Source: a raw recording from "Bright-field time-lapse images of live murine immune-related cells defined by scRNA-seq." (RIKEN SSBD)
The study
The depositors filmed single live mouse cells, then isolated each with an automated cell picker and assigned its type by single-cell RNA sequencing. One set covers three cell lines (T cell, leukemia, hematopoietic progenitor), the other primary blood CD4+ T, CD8+ T and B cells. No treatment or control condition is recorded.

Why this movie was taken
It is one of many recordings in a collection linking label-free images to sequencing-defined cell type, and was not chosen for any event. It shows one cell typed as leukemia line, from the three-line set, apparently imaged as a mixture (inferred from the file name). Greyscale bright field, Nikon Ti2-E, 20x, one focal plane; brightness is optical contrast and depends on focus, not a reporter. 30 frames, 1 min apart, 0 to 29 min. The field is 32 x 32 µm, enlarged 4x by bicubic interpolation (0.08 µm per pixel as shown; original 0.32 µm), with fixed contrast and no frames dropped or averaged. The crop appears re-centred on the cell, so travel cannot be measured. Medium, temperature and substrate are unknown.

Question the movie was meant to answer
No movie-specific question is stated; what do this cell's outline, size and internal texture look like over 29 min, and do they change?

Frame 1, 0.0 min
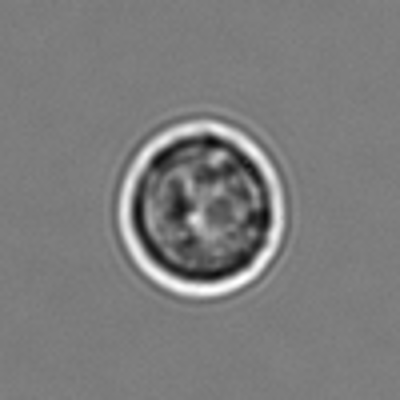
This is a single mouse leukemia cell, later typed by RNA sequencing, resting in its medium with no neighbour in view. Leukemia lines of this kind generally grow in suspension. The cortex, a thin actomyosin layer under the plasma membrane, pulls the surface toward a sphere, while osmotic balance sets the volume. In such blasts a large nucleus usually fills much of the cell, with mitochondria and vesicles crowded into the remaining cytoplasm. With no treatment recorded, the movie asks how far outline, size and internal texture vary over half an hour, and so what a label-free image can say about cell identity.

At the start the cell is rounded and intact, roughly 11 to 13 µm across depending on where in the edge fringe the membrane lies. Its continuous, strongly refracting rim suggests a sealed membrane, and it has no blebs, long protrusions or cleavage furrow. Slight flattening of one flank and a faint corner at the top hint that cortical tension is not perfectly uniform. The interior is coarsely mottled, as expected for organelles and chromatin of differing refractive index. A smooth, round body about 2 to 3 µm wide near the centre could be a nucleolus or a vacuole; one unlabelled focal plane cannot decide, nor does it show a clear nuclear boundary.

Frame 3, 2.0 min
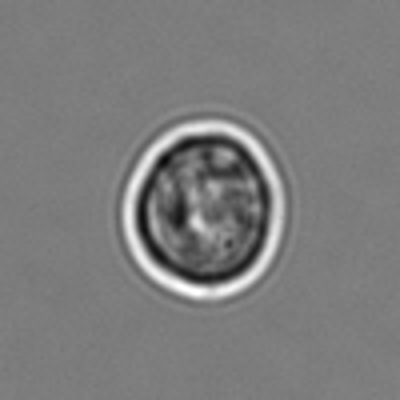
The cell keeps its size but reshapes its surface within two minutes, as expected of a live cortex whose actin and myosin, in other cells, turn over in tens of seconds. The flattened lower flank and the faint corner at the top round out, while the two upper flanks straighten, leaving a slightly egg-shaped outline. Local tension has probably shifted around the cell. With the rim unbroken and no bleb, there is no sign of lost cortical attachment or marked swelling.

The contents rearrange faster than the outline. The smooth central body blurs by 1 min and is barely distinguishable by 2 min, and the dense patch near the adjacent edge also fades, while a small dark granule comes into view in the lower cytoplasm. The bright spot and the dense region beside it stay roughly in place, arguing against a large roll of the cell. Organelles moving through the focal plane, or a slight tilt or focus shift, explain this more readily than a nucleolus dissolving.

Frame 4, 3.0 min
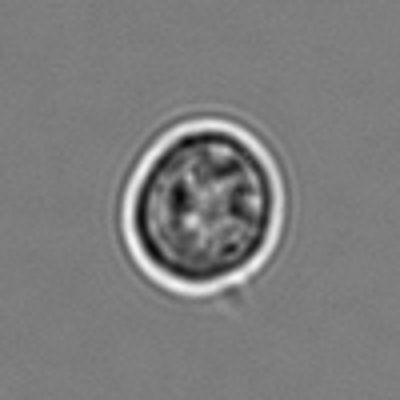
The cell has probably put out its first small protrusion. A faint, fan-like wisp reaches about 2 µm beyond the lower flank, and the membrane beside it has flattened, even dented slightly, where it was smoothly curved a minute ago. Its weak contrast could mean a thin sheet or a few fine processes, such as an actin-driven ruffle. It could equally be a thicker protrusion, a bleb included, lying above or below the focal plane, where its rim would not be sharp. The flattening hints that the cortex there is involved, but a scrap of debris touching the cell remains possible until the wisp is seen to grow, move or retract.

Elsewhere the outline and size hold, so the surface change is local. The interior is less settled: its pattern changes more in this minute than in either of the first two. The small granule near this flank now looks like a darker, elongated body over 1 µm long, and dense patches reappear along the adjacent side, while the bright spot persists. This favours organelles shifting through the focal plane or a slight tilt; a link to the protrusion is unproven.

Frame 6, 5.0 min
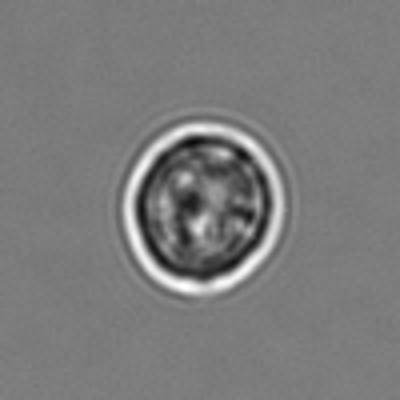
The cell's protrusion was short-lived and local. By 4 min the faint wisp on the lower flank has given way to a rounded knob that interrupts the refracting rim, with a dark core about 1 µm across inside a pale fringe of its own, roughly 2 µm in all. By 5 min the rim has closed over that spot. The protrusion has probably been drawn back into the surface, though a particle that touched the cell and left, or a process that slid out of focus, is not excluded.

The rounded form at 4 min weakens the case for a ruffle. A small bleb would fit: in other cells, blebs expand for about 10 to 30 s and are pulled back over 1 to 2 min as an actin cortex reforms inside them (PMC4632591). The flank beside the knob is left almost straight. A small cusp, where the rim is dimmed, now marks the lower pole about 2 µm from the knob; it may be the last of the same protrusion, shifted along the surface, or a new fold.

The outline is about 5% smaller in projected area than at the start. That is only 0.3 µm in diameter, so a slight change of height or focus could explain it without loss of volume. The elongated dark granule near that flank is no longer distinct, while the bright spot and dense region beside it persist, arguing against a large roll.

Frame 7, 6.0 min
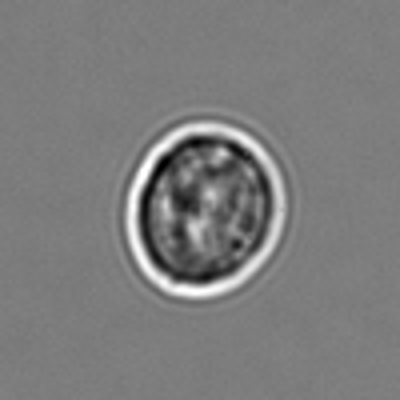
The cortex keeps shifting its folds and flat spots around the cell with little change in size. The cusp at the lower pole smooths out with no protrusion forming there, and a similar small notch now lies about 2.5 µm further round the lower edge. Knob, cusp and notch have thus appeared one minute apart, each 2 to 2.5 µm beyond the last in the same direction. A single fold may be travelling along the cortex, or one relaxed as another formed; one-minute sampling cannot tell. The interior does not turn with it, so the whole cell is not simply rotating. The flank beside the earlier knob stays nearly straight, while the upper flank on the notch's side flattens and dips slightly inward, making the cell a little more oval. Uneven actomyosin tension would explain this, though a slight tilt would also alter the profile.

Inside, a compact dark granule just under 1 µm across appears beside the flank that carried the earlier knob, while a dark body about 2.5 µm away fades. Transport over that distance in a minute is plausible for an organelle, but so is separate movement through focus. The bright spot dims in place and its dense neighbour persists, again arguing against a large roll.

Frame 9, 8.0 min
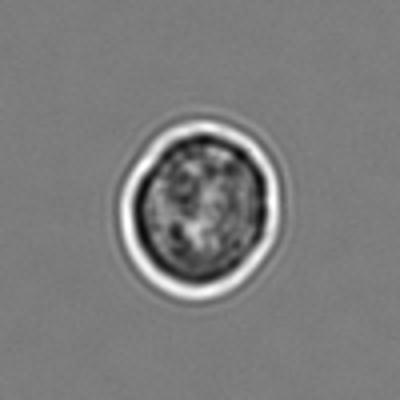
The cortex relaxes at one site and then bends inward at another, so the cell changes shape without clearly changing size. The lower notch is gone by 7 min, leaving a smooth pole and no new notch next to it, so this fold more likely relaxed than kept travelling. By 8 min the upper flank that had dipped at 6 min, and was nearly straight at 7, is clearly concave beside a more peaked upper pole, and the opposite side has straightened. Locally stronger actomyosin contraction, or a membrane fold, could produce this shallow dent. It is too shallow and one-sided to suggest a cleavage furrow. The lower flank that carried the knob is slower to recover: it has stayed nearly straight since the knob was lost, so its cortex may still be stiffer or more contractile than its surroundings.

Inside, a dark body appears beside the straightening side at 7 min and is lost by 8, while the granule near the old knob fades, consistent with organelles crossing the focal plane. A dark granule sharpens beside the persistent bright spot. The neighbouring dense region loosens into smaller patches but stays in place, again arguing against a large roll.

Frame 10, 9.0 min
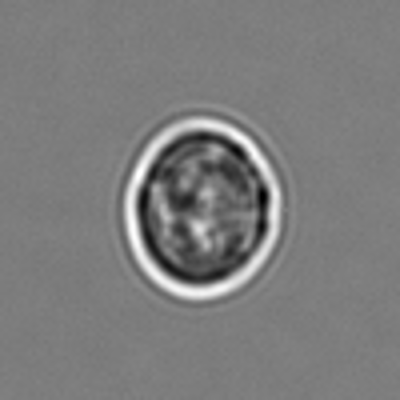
The cortex releases the dent on the upper flank within a minute and bends on the opposite side instead, so these dents last only a minute or two. The concave flank is now gently convex, though still flatter than the rest of the outline, and the lower flank beside the old knob eases a little as well. Across the cell, the upper side flattens and dips slightly, above a low, blunt shoulder about 4 µm wide. Actomyosin tension has probably eased at one site and risen at another. The shoulder may be cytoplasm pushed toward a weaker stretch of cortex, but it is too shallow to call a bleb, and a slight tilt could also alter the profile. The cell looks marginally more oval, with no clear change in size.

Just under the shoulder, two dark patches about 2 µm apart appear against the rim. They could be organelles pressed to the cortex or refraction at the newly angled surface. Deeper inside, the granule beside the bright spot softens, while the loosened dense region regains a compact dark core, so its scattering at 8 min was not lasting. The bright spot stays in place.

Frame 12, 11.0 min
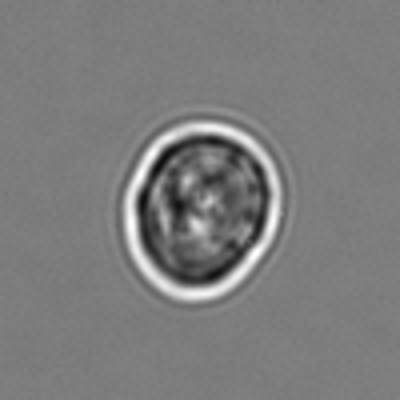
The cortex pulls the shoulder back in within a minute, then bends inward at two roughly opposite places. By 10 min the flattened side has rounded out, while the opposite upper flank, which carried the 8 min dent, straightens again. By 11 min that flank dips, about 2 µm lower than before, and the lower flank that once carried the knob, which had eased at 9 min, straightens and then bends inward more than at any time since the knob was lost. A third, weaker flat stretch has formed on the other lower flank. The cell is now a skewed oval, nearly 20% longer than wide, at unchanged size. The return of both dents near their old places suggests that these stretches repeatedly build actomyosin tension, although a slight tilt could produce part of the pattern. The paired indentations are shallow, and no chromosome plate is evident, so there is little reason to call this a furrow; in dividing cells one would deepen steadily.

The two dark patches under the shoulder disappear with it, which favours refraction at the angled surface over organelles, though drift out of focus could look the same. Deeper inside, the dense region draws out into a streak beside the persistent bright spot. Their retained places again argue against a large roll.

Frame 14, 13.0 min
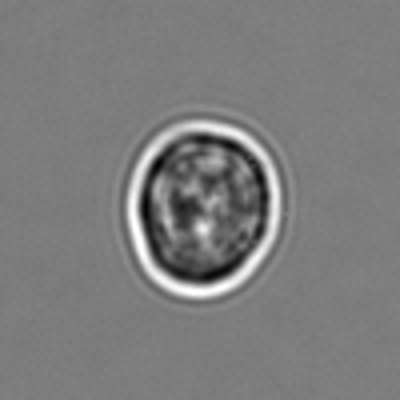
The cortex eases both indentations of 11 min within a minute, so they were not an early cleavage furrow, which would be expected to hold its place and deepen. By 12 min the dipped upper flank and the opposite lower flank are both convex again, though still flatter than the rest of the outline, and the upper pole becomes more peaked. By 13 min that pole is blunt again, and flattening strengthens on both lower flanks: the one that carried the knob, which had only partly recovered, and the other, which had been weakly flat since about 10 min. Tension has probably shifted toward the lower part of the cell, which now tapers, though a slight tilt could contribute. With an unbroken rim, no bleb and no clear change in size, this looks like surface reshaping at roughly constant volume.

Inside, the dense streak gathers back into a broader patch. The bright spot below it tightens into a compact point, while another bright patch above it fades by 13 min. Small organelle movements or a slight focus change could do this, and the retained layout still argues against a large roll.

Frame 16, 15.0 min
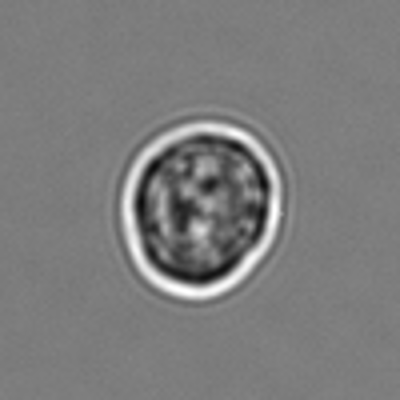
The cortex deepens one dent while easing another, so contraction has probably become more lopsided. Of the two lower flanks that flattened further at 13 min, the one away from the old knob dips slightly at 14 and is straight rather than concave by 15. The other, beside the old knob, stays straight at 14, then bends inward by 15. This second flank has been flatter than the rest of the cell since the knob was lost at 5 min, with partial easing at 9 and 12 min. Brief dents therefore seem to come and go on top of a longer-lasting local change. A locally persistent actomyosin patch or a stiff membrane fold could hold it; a slight tilt could exaggerate it. With no matching dent opposite, it still does not look like a cleavage furrow. The cell is perhaps marginally broader, but within edge uncertainty, so volume has probably held.

Inside, a dark band above the centre gives way to a compact body about 1 µm across by 15 min, while the bright spot loses its sharp point. Organelles shifting through focus could do both. The dense region beside the bright spot keeps its place, so the cell has not rolled far.

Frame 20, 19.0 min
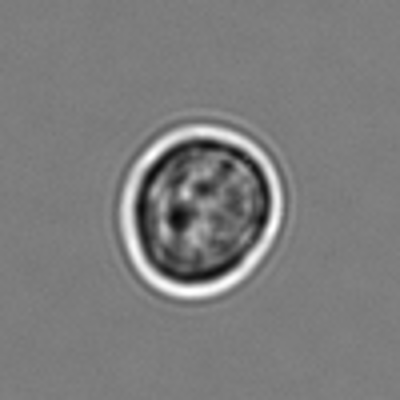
The cortex stops deepening the lower-flank dent, so the strengthening, lopsided contraction I inferred at 15 min was a brief peak. The flank is nearly straight at 16 min, dips slightly again at 17, then stays almost flat to 19. Deep bending is therefore brief, but this stretch has resisted rounding since the knob was lost at 5 min, apart from partial easing at 9 and 12, perhaps because residual myosin tension or a stiffer patch of cortex holds it. The other lower flank also stays flat to 18 min, keeping the cell tapered toward its lower pole, and only starts to ease at 19. The upper flank opposite the old knob site then straightens, leaving a slightly skewed oval. Without deepening indentations this is still not a furrow, and the cell shows no clear swelling or shrinkage.

Inside, the dense region gathers into a compact dark body nearly 2 µm across by 19 min as the bright spot beside it fades. The smaller body above the centre blurs from 16 to 18 min, then sharpens almost where it was. Such joint changes suggest lasting structures shifting slightly through focus rather than dissolving and reforming; whether they are nucleoli, chromatin or organelles remains open.

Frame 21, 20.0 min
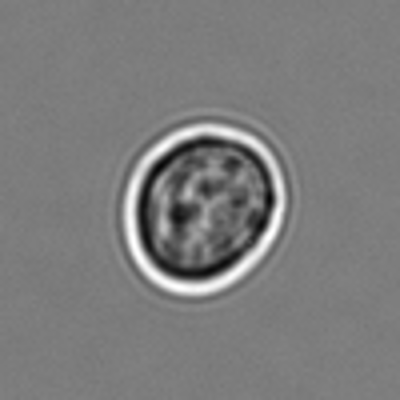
The cortex becomes slightly more angular, with tension probably rising again along two roughly opposite flanks. The upper flank that had straightened by 19 min is flatter still, sharpening the upper pole into a blunt corner. Opposite it, the flat stretch on the lower flank extends toward the side of the cell and ends at a second soft corner. That flank has now stayed flatter than its surroundings for about 15 minutes, easing only in part at 9 and 12 min, which supports a stiffer or more contractile patch of cortex there, although a tilted cell could show a similar profile. The paired flattening stays shallow and size is unchanged, so a furrow remains unlikely.

Inside, the large dense body loosens a little and the smaller one above the centre broadens, but both keep their places, as expected of lasting structures moving slightly through focus. Dark patches strengthen near the side corner; as with the 9 min shoulder, they could be organelles or, for those against the rim, refraction at the angled surface.

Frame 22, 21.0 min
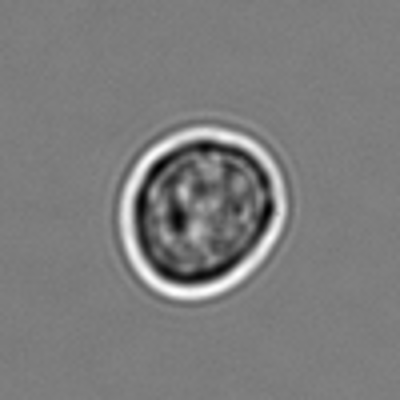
The cortex releases tension along part of one of the two flanks that had flattened. The lower stretch of the upper flank now bows outward, blunting the pole, but the stretch nearer the pole remains flatter than the rest. Opposite it, the lower flank stays nearly straight and the side corner sharpens. That lower flank has now stayed flat for about 16 minutes, with two partial easings, again favouring a stiffer or more contractile patch of cortex, though a tilt could add to it. The partial loss of the opposite flattening counts further against a furrow. The cell looks slightly broader, within edge uncertainty.

Inside, the large dense body tightens into a dark oval about 2 µm long and a bright spot returns beside it, while the smaller body above the centre fades in place, consistent with lasting structures shifting through focus. Most inner patches near the side corner fade although the corner sharpens, making organelles likelier than edge refraction for those; the dark thickening at the corner's rim persists and still fits refraction.

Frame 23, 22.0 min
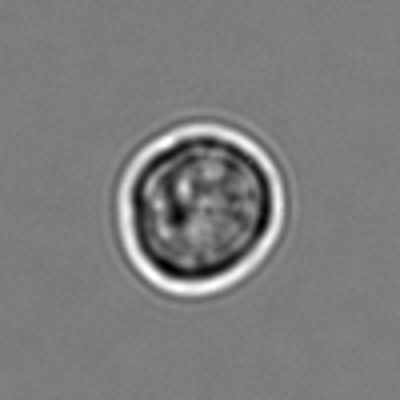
The cortex eases the side corner within a minute, making the cell rounder at unchanged size. The lower flank now curves into the side, and only a shorter stretch stays straight or faintly dipped. The stiffer or more contractile patch I proposed has therefore probably relaxed at its outer end while persisting nearer its middle, about 17 minutes after the knob was lost there. Roughly opposite, the part of the upper flank nearest the pole, which had stayed flat, bends into a small, shallow notch about 1 µm wide with a bright rim, perhaps a membrane fold or renewed local tension. This fits a stretch that repeatedly bends and recovers, but the notch is too slight to suggest a furrow.

The dark thickening at the corner's rim spreads out as the corner rounds, further supporting refraction at the angled surface. Deeper inside, the large dense body shortens and trails a dark arm toward the upper flank. The bright patch above it strengthens as the one below fades, probably reflecting a slight tilt or focus shift, since the overall layout holds.

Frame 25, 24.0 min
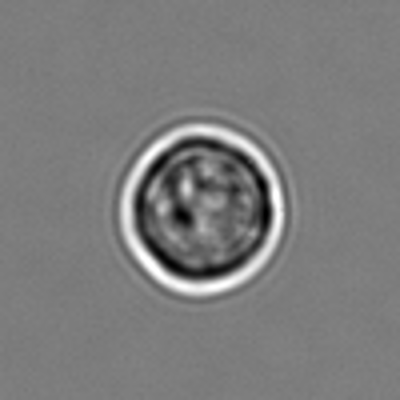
The cortex lets go of the long-lasting flat stretch on the lower flank, after holding it for one minute more. At 23 min that flank is still straight and the side corner sharpens, while the upper flank opposite loses its notch and bows outward. By 24 min the lower flank curves outward and the corner has softened, so the stiff or contractile patch I proposed has probably relaxed, nearly 20 minutes after the knob was lost there. The cell is now at its roundest, less than 5% longer than wide. A hold of this length is long for cortical actin and myosin, which in other cells are replaced in tens of seconds, so the tension was probably renewed in place, unless tilt or a lasting fold kept the flank flat. Tension may now be rising elsewhere: the upper flank and the other lower flank straighten, and a slight dip appears on the side above the former corner. Size holds and no furrow forms.

Inside, the dense body compacts at 23 min and narrows by 24, losing its dark arm, while the bright patch above it stays. A smooth, paler round area nearly 2 µm wide emerges near the centre. It recalls the body seen at the start, but one focal plane cannot establish that they are the same.

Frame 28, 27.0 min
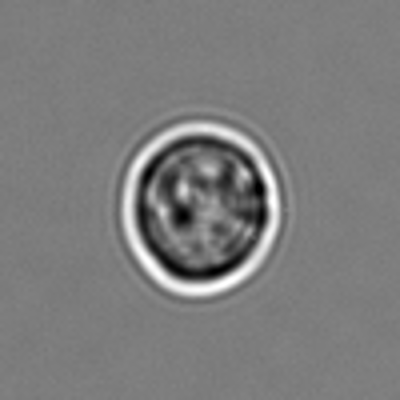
The cortex tightens again close to where it had just let go, more mildly and about 2 µm nearer the side. By 25 min the side end of the lower flank is straighter and the soft side corner is back, while the upper flank opposite and the side dip round out; the middle of the old flat stretch stays gently convex. At 26 min a shallow dip sits just below the corner; by 27 it has eased, and the side above the corner dips again as the other lower flank flattens. This alternation around one corner suggests a stretch of cortex that repeatedly builds and loses actomyosin tension, though tilt could contribute. The cell is slightly narrower and more oval, within edge uncertainty, and no furrow forms.

Dark streaks appear under the side dip with it, probably refraction at the bent surface or organelles pressed there. The smooth central area fades by 26 min, so it was not stably in focus. The dense body rounds up but, like the bright patch above it, keeps its place, arguing against a large roll.

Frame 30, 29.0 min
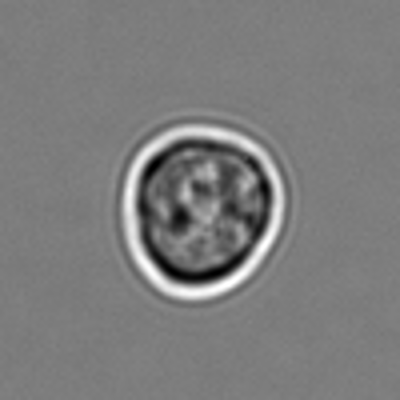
The cortex again lets go of one dent and tightens elsewhere, so the cell ends the movie angular but about the same size. The side dip above the soft corner bows outward by 28 min, and by 29 min this upper side forms a broad shoulder. Both lower flanks then tighten: the recurrent one straightens and dips slightly, and the other, which had last dipped at 14 min, bends in again about as far. The upper pole flattens between two shoulders, leaving a shape tapered toward the lower pole. Shifting actomyosin tension probably drives this, with tilt a possible contributor; the shallow pairing alone does not indicate a furrow.

The streaks under the side dip largely fade as it rounds, favouring refraction there, though dark patches deeper inside remain. The dense body keeps its place as the bright spot above it dims, and a pale central area returns, consistent with lasting structures moving through focus.

Over 29 min, the cell's rim stays sealed and its projected area changes by only about 5%, most of that a slight fall in the first five minutes, while outline and texture vary from minute to minute. A single image would therefore capture only a passing state, and this movie alone cannot show which features identify leukemia cells.

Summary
This rounded leukemia cell balances osmotic volume control against a contractile cortex. Actomyosin was not labelled, so its role is inferred. The rim closed again after one brief interruption, and no furrow formed. The cell was about 11.4 µm across at its edge and 12.6 µm at its bright rim; its projected area fell by about 5% in the first 5 min and then stayed within about 2%. Within that size the outline kept changing. A faint wisp at 3 min gave way to a rounded knob at 4 min, gone by 5 min; a cusp and then a notch followed at 2 to 2.5 µm steps round the lower edge. True dents lasted a minute or two, but some flat stretches lasted far longer. The lower flank beside the knob stayed flat from 5 to 23 min, easing in part at 9 and 12. The other lower flank was flat from about 10 to 18 min. Both dipped again at 29 min. Shifting local tension probably explains this, though tilt could contribute. Small granules came and went within minutes, while a dense region stayed within about 1 µm of one place and gathered into a compact body from 19 min. Movement through focus explains this more readily than dissolving and reforming.

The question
The movie answers the descriptive question partly. The outline clearly changes: nearly round at 0 min (6% longer than wide), most oval at 10 to 11 (nearly 20%), roundest at 24 (5%) and angular at 29. Size changes little, but one focal plane gives an outline, not a volume. Texture also changes: the smooth central body of 0 min is barely distinguishable by 2 min, and the dense region is a loose patch at 13 but compact at 21 and 29. Another leukemia cell in the collection kept almost the same texture for 29 min, so these changes exceed imaging noise; how much is rearrangement rather than tilt stays unresolved. Two further leukemia cells made much larger protrusions and travelled several micrometres, so behaviour varies widely within this type, and one cell cannot show which features mark leukemia identity.

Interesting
1. The flank beside the knob may have kept an altered cortex after the protrusion was lost: it was normally curved before, and flat for nearly 20 min after. The flattening is well supported; a cortical cause is only moderately so. Labelled myosin and actin, with a myosin inhibitor such as para-nitroblebbistatin, could test it.

2. The wisp and knob (3 to 5 min) are probably a small retracted protrusion. My confidence is moderate: other leukemia cells in the collection show similar faint wisps and make protrusions that come and go within a minute or two, and the knob's rounded cap and short life fit a bleb, which other cells pull back in 1 to 2 min (PMC4632591). Debris is not excluded. Imaging every few seconds with membrane and actin markers should separate bleb from ruffle: a bleb would usually start without actin, a ruffle with it.

3. The cell neither spun nor, probably, travelled: its interior turned by no more than about 8 degrees in any minute, and it stayed within about 1 µm of the faint background pattern. It may be weakly attached or simply settled, and a slow tilt is not excluded. I am fairly sure it did not spin, less so about travel because the background is faint, and unsure of the dense region's identity. Gentle flow or interference reflection could test attachment; a DNA dye with optical sections could place the region.

